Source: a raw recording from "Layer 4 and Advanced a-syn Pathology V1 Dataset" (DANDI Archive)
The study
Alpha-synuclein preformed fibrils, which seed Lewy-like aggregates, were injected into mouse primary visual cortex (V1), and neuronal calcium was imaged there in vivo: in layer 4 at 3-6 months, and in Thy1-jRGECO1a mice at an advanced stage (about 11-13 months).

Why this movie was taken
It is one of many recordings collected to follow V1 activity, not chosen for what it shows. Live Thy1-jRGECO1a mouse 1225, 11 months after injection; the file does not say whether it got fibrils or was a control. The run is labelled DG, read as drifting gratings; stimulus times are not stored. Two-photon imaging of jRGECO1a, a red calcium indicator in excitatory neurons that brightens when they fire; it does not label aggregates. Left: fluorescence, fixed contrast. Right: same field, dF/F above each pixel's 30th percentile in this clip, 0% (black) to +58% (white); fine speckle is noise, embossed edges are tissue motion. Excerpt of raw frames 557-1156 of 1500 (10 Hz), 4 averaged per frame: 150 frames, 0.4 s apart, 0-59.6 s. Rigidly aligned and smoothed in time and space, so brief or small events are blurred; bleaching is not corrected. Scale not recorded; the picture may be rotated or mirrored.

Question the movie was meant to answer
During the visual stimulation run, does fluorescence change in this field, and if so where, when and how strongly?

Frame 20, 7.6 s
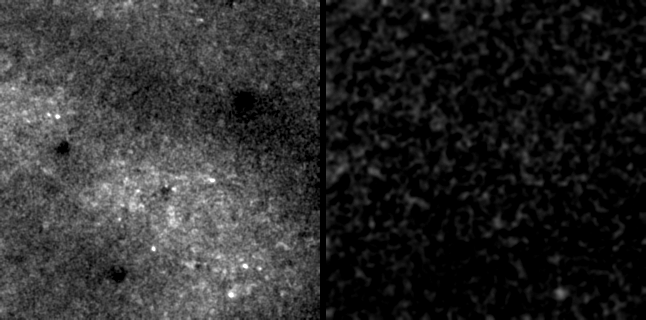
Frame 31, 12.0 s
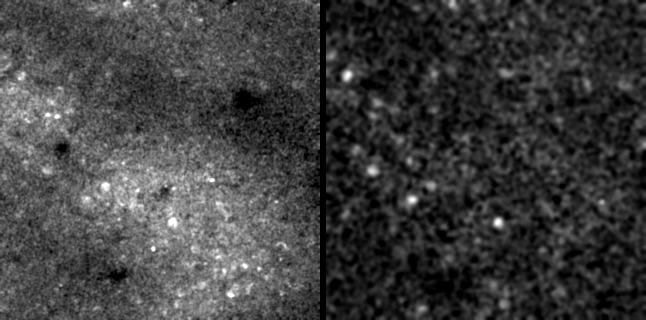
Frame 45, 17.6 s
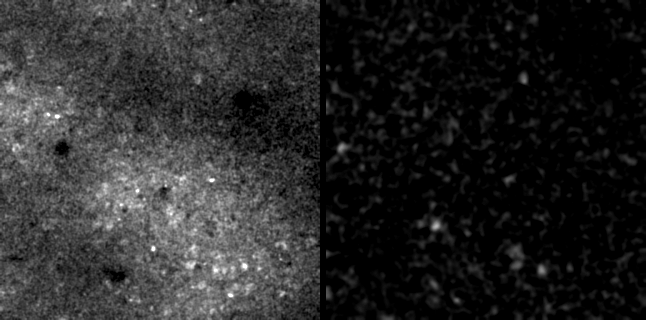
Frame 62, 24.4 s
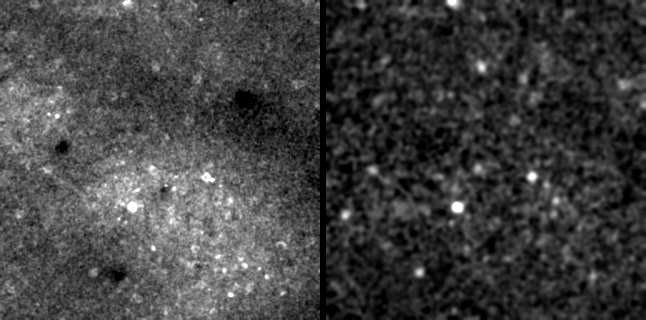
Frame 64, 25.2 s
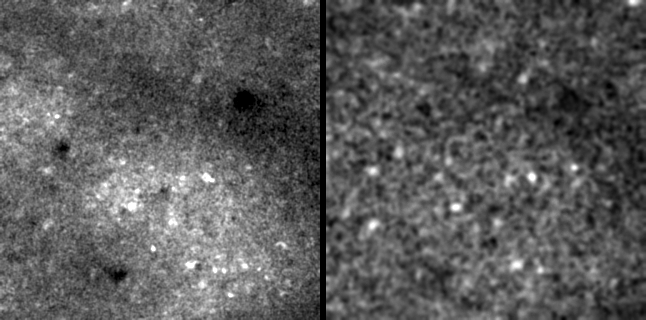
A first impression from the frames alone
One strongly active neuron joins two different co-active groups on different bouts. Seen: at 24.4, 47.6 and 56.0-56.4 s the neuron below and left of the central vessel is at or near the top of the scale together with the farther neuron right of that vessel and the cell beside the lower vessel. A weaker version without a clear third member appears at 4.8 s. At 40.8 and 44.0-44.4 s the same neuron is equally strong, but those two partners are absent, and another cell farther right and lower in the neuropil is active instead. The notes record each cell but not this partner switch. A shift or global brightness change would not easily swap distant partners while one cell stays unchanged. Inference: a broadly tuned cell shared by two stimulus-specific groups, or membership in two recurrent ensembles.

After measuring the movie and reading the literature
"Alternate" partner also fires in two triplet bouts
A busy nerve cell in mouse visual cortex seemed to fire with one set of cells on some occasions and with a different cell on others, but in two of the three bouts of the first set that different cell was active too, so the two sets do not strictly take turns; why they mix is untested.

The test that would decide the cause, aligning each bout to grating direction, cannot be run because stimulus times are missing. What follows concerns which cells were active together in one 60 s excerpt.

The reader proposed that one very active neuron (A) joins B and C on some bouts and a different cell, D, on others. Part of this is there. A, B and C rise together in three of three named bouts (24.4, 47.6, 56 s). In two of two others (40.8, 44.4 s) B and C are at or near noise while A and D are strong.

The replacement is not there. D is active in two of the three triplet bouts, at the level it has at 40.8 s (0.47 and 0.48 against 0.48), for all nine ROI choices tried. It is visible in the rise panel too. Across twelve bouts of A, B and D appear together twice, B alone three times, D alone four times and neither three times. A's own "equally strong" response cannot be judged because its centre is nearly all clipped.

Given A, B and D are uncorrelated within shuffle limits (-0.09), as are C and D (0.03). Strict alternation on the same bouts would give about -0.8 and was always detected when planted. Weak separation is not excluded: the test finds 60% exclusivity only 43% of the time and has about 15% false positives. Some measurements lean that way. A further cell, E, is negatively related to D given A's flank (-0.33, p 0.008, one of six tests), and B-D and C-D reach about -0.3 in the second half. Two loosely separate sets sharing A thus remain possible.

Image handling is unlikely to have made the main result. Residual movement is at most 0.45 px and image similarity is steady. Averaging four frames and smoothing could merge events under about a second apart: near 24 s D peaks slightly before B and C. Near 47 s, however, D stays high throughout B's peak. The excerpt limits the count to twelve bouts.

My reading, an inference, is overlapping partners in varying mixtures, from shared tuning, response variability or soft ensembles. All are ordinary: neurons shared between ensembles, and strongly variable single-trial grating responses, are described in mouse visual cortex. The same cells could not be found in this mouse's two other movies. A general search for switching hubs exceeded shuffle in three of five movies but missed its own planted control, so it says nothing. No paper from this dataset was found. Injection status is unknown, so nothing can be linked to alpha-synuclein.

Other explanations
1. Two strictly alternating groups sharing A: 3%. Against: D in 2 of 3 triplet bouts; strict switching would give a B-D partial near -0.8, observed -0.09.
2. Two soft groups (A+B+C+E; A+D), sometimes recruited together, with a weak tendency to separate: about 30%, within the chosen reading. For: B-C 0.57, B-E 0.66, C-E 0.63, A-D 0.62; E-D -0.33; second-half values. Against: B-D and C-D within shuffle; G joins at 56 s but not 47 s, E strongly at 56 s and hardly at 47 s.
3. Overlapping tuning plus response variability: about 55%, within the chosen reading. Consistent with mixed combinations; untested without stimulus times.
4. Motion or focus: below 3%; shift at most 0.45 px and unchanged similarity.
5. Global brightness: below 3%; correlations persist after removing it (A-D 0.57, A-C 0.43, A-B 0.34).
6. Time averaging merging successive events: under 10%. Near 24 s D peaks one to two frames (0.4-0.8 s) before C and B; near 47 s D and A rise one frame earlier, but D stays at 0.38-0.48 over the five frames of B's peak.
7. Saturated display drawing the reader's eye from D (about 200 of 255): plausible reason for the misreading; inference.

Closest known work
Nearest: PMC8376248 (opened, passages read): two-photon imaging of layer 2/3 pyramidal cells in mouse visual cortex; about 50% of neurons belonged to one stable ensemble, less than 20% to more than one. Same: a neuron co-active with more than one set. Differs: ensembles defined statistically, recorded over weeks; here four cells in 60 s. Nothing is left as new beyond one untested example in a mouse of unknown injection status.
PMC5955581 (opened, passages read): mouse V1 layer 2/3, drifting gratings; single-trial responses are highly variable, with weak or absent responses to preferred directions. Same: varying mixtures. Differs: known stimuli.
PMC8643497 (opened, passages read): striatal fibril seeding, somatosensory cortex; pairwise correlations raised during whisking, not at rest. Differs: region; no partner analysis in the passages read.
PMC11015011 and PMC5054398: listings only.

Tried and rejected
Motion/focus, global brightness, ROI choice: rejected as explanations. Same cells in this mouse's two other movies: fields do not match by translation. Disjoint-partner counts: first version 612 vs 477-759; stricter version above shuffle in 3 of 5 movies but blind to planted hubs, so nothing is drawn from it. My planted-switch control first tested only perfect exclusivity; the graded version showed low power for weak exclusivity, so I narrowed the claim from 'independent' to 'not strictly alternating'. Frame 1 value of D (0.53) may be a clip-edge value; dropping it changed nothing material. A 4 s rhythm (autocorrelation 0.26 global, 0.07 per-cell mean) is only a hint and not used.

